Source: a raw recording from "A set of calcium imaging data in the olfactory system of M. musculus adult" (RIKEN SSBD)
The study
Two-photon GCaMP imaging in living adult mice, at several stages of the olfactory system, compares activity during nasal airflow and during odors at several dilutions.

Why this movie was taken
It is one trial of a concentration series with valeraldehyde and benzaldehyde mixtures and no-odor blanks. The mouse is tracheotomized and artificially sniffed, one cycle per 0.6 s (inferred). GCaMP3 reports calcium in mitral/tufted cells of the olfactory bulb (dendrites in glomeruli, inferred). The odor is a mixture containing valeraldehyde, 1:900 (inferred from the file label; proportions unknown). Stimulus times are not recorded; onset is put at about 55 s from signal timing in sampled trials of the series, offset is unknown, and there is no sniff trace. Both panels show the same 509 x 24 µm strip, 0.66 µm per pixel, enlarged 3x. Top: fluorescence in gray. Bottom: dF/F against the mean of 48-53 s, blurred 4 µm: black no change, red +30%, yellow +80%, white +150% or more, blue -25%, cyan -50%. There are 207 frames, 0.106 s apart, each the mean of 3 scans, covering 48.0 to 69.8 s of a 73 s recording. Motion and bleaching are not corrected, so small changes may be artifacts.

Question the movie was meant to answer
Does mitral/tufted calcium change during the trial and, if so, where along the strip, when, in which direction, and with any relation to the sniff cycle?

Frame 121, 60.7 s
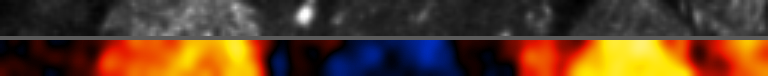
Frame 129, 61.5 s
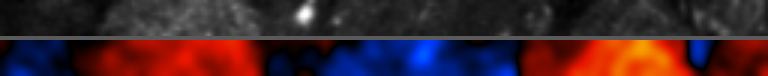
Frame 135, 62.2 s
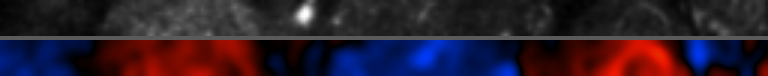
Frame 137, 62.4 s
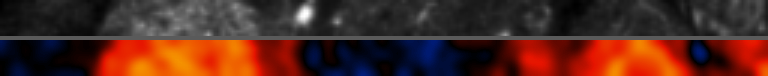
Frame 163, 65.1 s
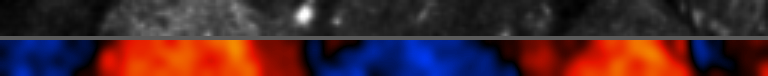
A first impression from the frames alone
The second wave has a different glomerular ranking from the late first wave, as if the odor message changed rather than just returned. Seen: near 60.7 s the dim glomerulus (about +85%) exceeds the broad patch (about +58%). At 63.7-64.3 s the broad patch leads (about +75% against +68%), and the strip's end, strong in the first wave, joins only weakly. One fading stimulus acting through fixed sensitivities would not readily reverse the order unless adaptation recovers at different rates. Known: odorants in mixtures can antagonize each other at receptors, and molecules differ in uptake and release from mucus. Inference: valeraldehyde and benzaldehyde could clear at different rates, so the second wave could be one component alone, or release of some receptors from mixture antagonism. An off response or circuit rebound remains possible.

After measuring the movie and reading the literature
Balance between two glomeruli shifts after odor
In one trial in one mouse, the balance between two patches of the olfactory bulb changed when activity returned after an odor pulse, and it changed in the three other odor trials too though not always in the same direction; the cause was not tested.

What cannot be tested comes first. The cause of the second wave needs odor vapor at the nose, valve and sniff traces, receptor-terminal imaging, each aldehyde alone and repeats. None is in these files, and the condition has one trial.

Seen: after the odor pulse the signal dips, then returns. Over whole sniffs the broad/dim ratio is 0.67-0.70 late in the pulse and 1.08-1.14 in the return, in both halves of each patch, and it survives displacement by up to 2 px. But broad also led at the start (1.22), so this pair returns to its early balance, and which patch is 'ahead' depends on the normalization; only the ratio change (raw 2.28, 1.29, 2.14) is robust. The strip end does not return: end/dim 0.85, 0.65, 0.43. Blur, averaging and excerpting do not explain the ratio change; baseline division does produce the crossing.

In other trials the balance moves toward the broad patch in 2 of 3 and away in 1 of 3; the blank has no afterwave. Bz 1:300 is clearest: the broad patch is silenced during the pulse (-0.02 against dim 1.04), then rises to about 0.45 as dim fades.

Two tests went against simple accounts. If one drive merely returned after adaptation, post-offset ratios should stay inside the first-wave range; broad/dim does in 2 of 4 odor trials, and the end fails in both Val trials even after subtracting the blank. If the second wave were just weaker Val mixture, dilution should favor the broad patch; ninefold dilution left late broad/dim unchanged (0.64 against 0.69), and Val 1:8100 leaves only dim and some end afterward. The Bz pair alone supports reordering by strength.

I still put falling odor strength read through glomeruli with different concentration dependence and adaptation first, at about 45% (inference), because non-monotonic M/T glomeruli are known (PMC11908152). Unequal clearance of components is at 27%: it explains the failures more directly, but the two-source map fit (R2 0.964) is matched by other pairs (0.970, 0.971) and barely beats the early map alone (0.943). Bulb rebound is at 20%; sniff modulation (0.146 against 0.042 at baseline) argues against it only weakly, since baseline is sniff-locked too.

So: a real ratio change, an overstated ranking reversal, cause open. What is left as new is a single-trial description of a post-offset wave with altered balance; the source paper could not be read.

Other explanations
A. Components of the mixture clear at different rates (about 27%). For: dim-only afterwave after Val 1:8100, broad-only after Bz 1:2700; weighted sum (0.62, 1.68) fits the Val 1:900 second-wave map at R2 0.964; it explains failures (a) to (c) more directly. Against: two free weights against one for the early map (0.943); other pairs fit as well or better (Val8100 late + Bz2700 post 0.971; Bz2700 post + Bz300 post 0.970), so not discriminating; mixture contents unknown. Needs components alone: cannot be run.
B. Bulb-intrinsic rebound or afterimage without odor (about 20%). For: the broad rebound is largest (0.57) after the deepest silencing, Bz 1:300; baseline is itself sniff-locked, so locking does not exclude it. Against: broad also rises in Val 1:900 (0.39) and Bz 1:2700 (0.24) without prior silencing; dim rises after the notch in 3 of 4 odor trials (0.28 to 0.55, 0.56 to 0.76, 0.59 to 0.74) within 62.9-64.0 s, suggesting a common input; but dim does not in Bz 1:2700 and broad does not in Val 1:8100, so the shared rise is 3 of 4 per patch, not general.
C. Release from receptor antagonism (about 5%): untested.
D. Artefact for the ratio change (about 3%): motion, bleaching and scale checks are negative; the blank's own +0.2 to +0.4 in the main glomeruli at 55.5-61.2 s (airflow step or contamination, inference) mixes into the first wave, but subtracting it leaves 1.40, 0.62, 1.19. For the stated crossing of absolute dF/F values, normalization is decisive.

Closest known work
Nearest opened: PMC11908152 (passages). Mitral/tufted glomeruli in awake mice; nearly half rise then fall with concentration, mostly the sensitive ones, attributed to intra- and interglomerular inhibition. Same: glomerular M/T calcium, strong odor reduces some glomeruli. Differs: concentration series; passages read do not treat the period after odor offset or mixtures. LEFT AS NEW: only a description, in single trials, of a post-offset wave whose glomerular balance differs from the late pulse.
PMC8369031 (opened, passages): review; receptor neurons differ in sensitivity and recovery, M/T patterns reorganize over breaths; lists Patterson et al. 2013 (PNAS, odor afterimage), not found by search and not read, which could reduce novelty further.
PMC6397952 (opened, passages): some M/T cells respond to concentration decrements; spikes, not glomeruli.
PMC8059884 (opened, passages): adapting, facilitating and suppressive glutamate input by odorant, concentration and glomerulus, some outlasting the odor; no reordered second wave in the passages read.
PMC7335155 (abstract in search only): widespread antagonism in receptor neurons.

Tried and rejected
Motion, bleaching, saturation and color scale as the source of the ratio change. Subtracting the blank: reversal stays. Recovery from adaptation as a sufficient account: rejected for the strip end in both Val trials and for broad/dim in 2 of 4 trials. Dilution of the unchanged Val mixture as a sufficient account: not supported (map r=0.951 early and 0.892 late for Val 1:8100, below the trial's own early map 0.960). Map regression to name components: not discriminating. Sniff phase: not interpretable without a sniff trace. My first draft overstated a rise 'shared across odor trials'; it is 3 of 4 per patch.

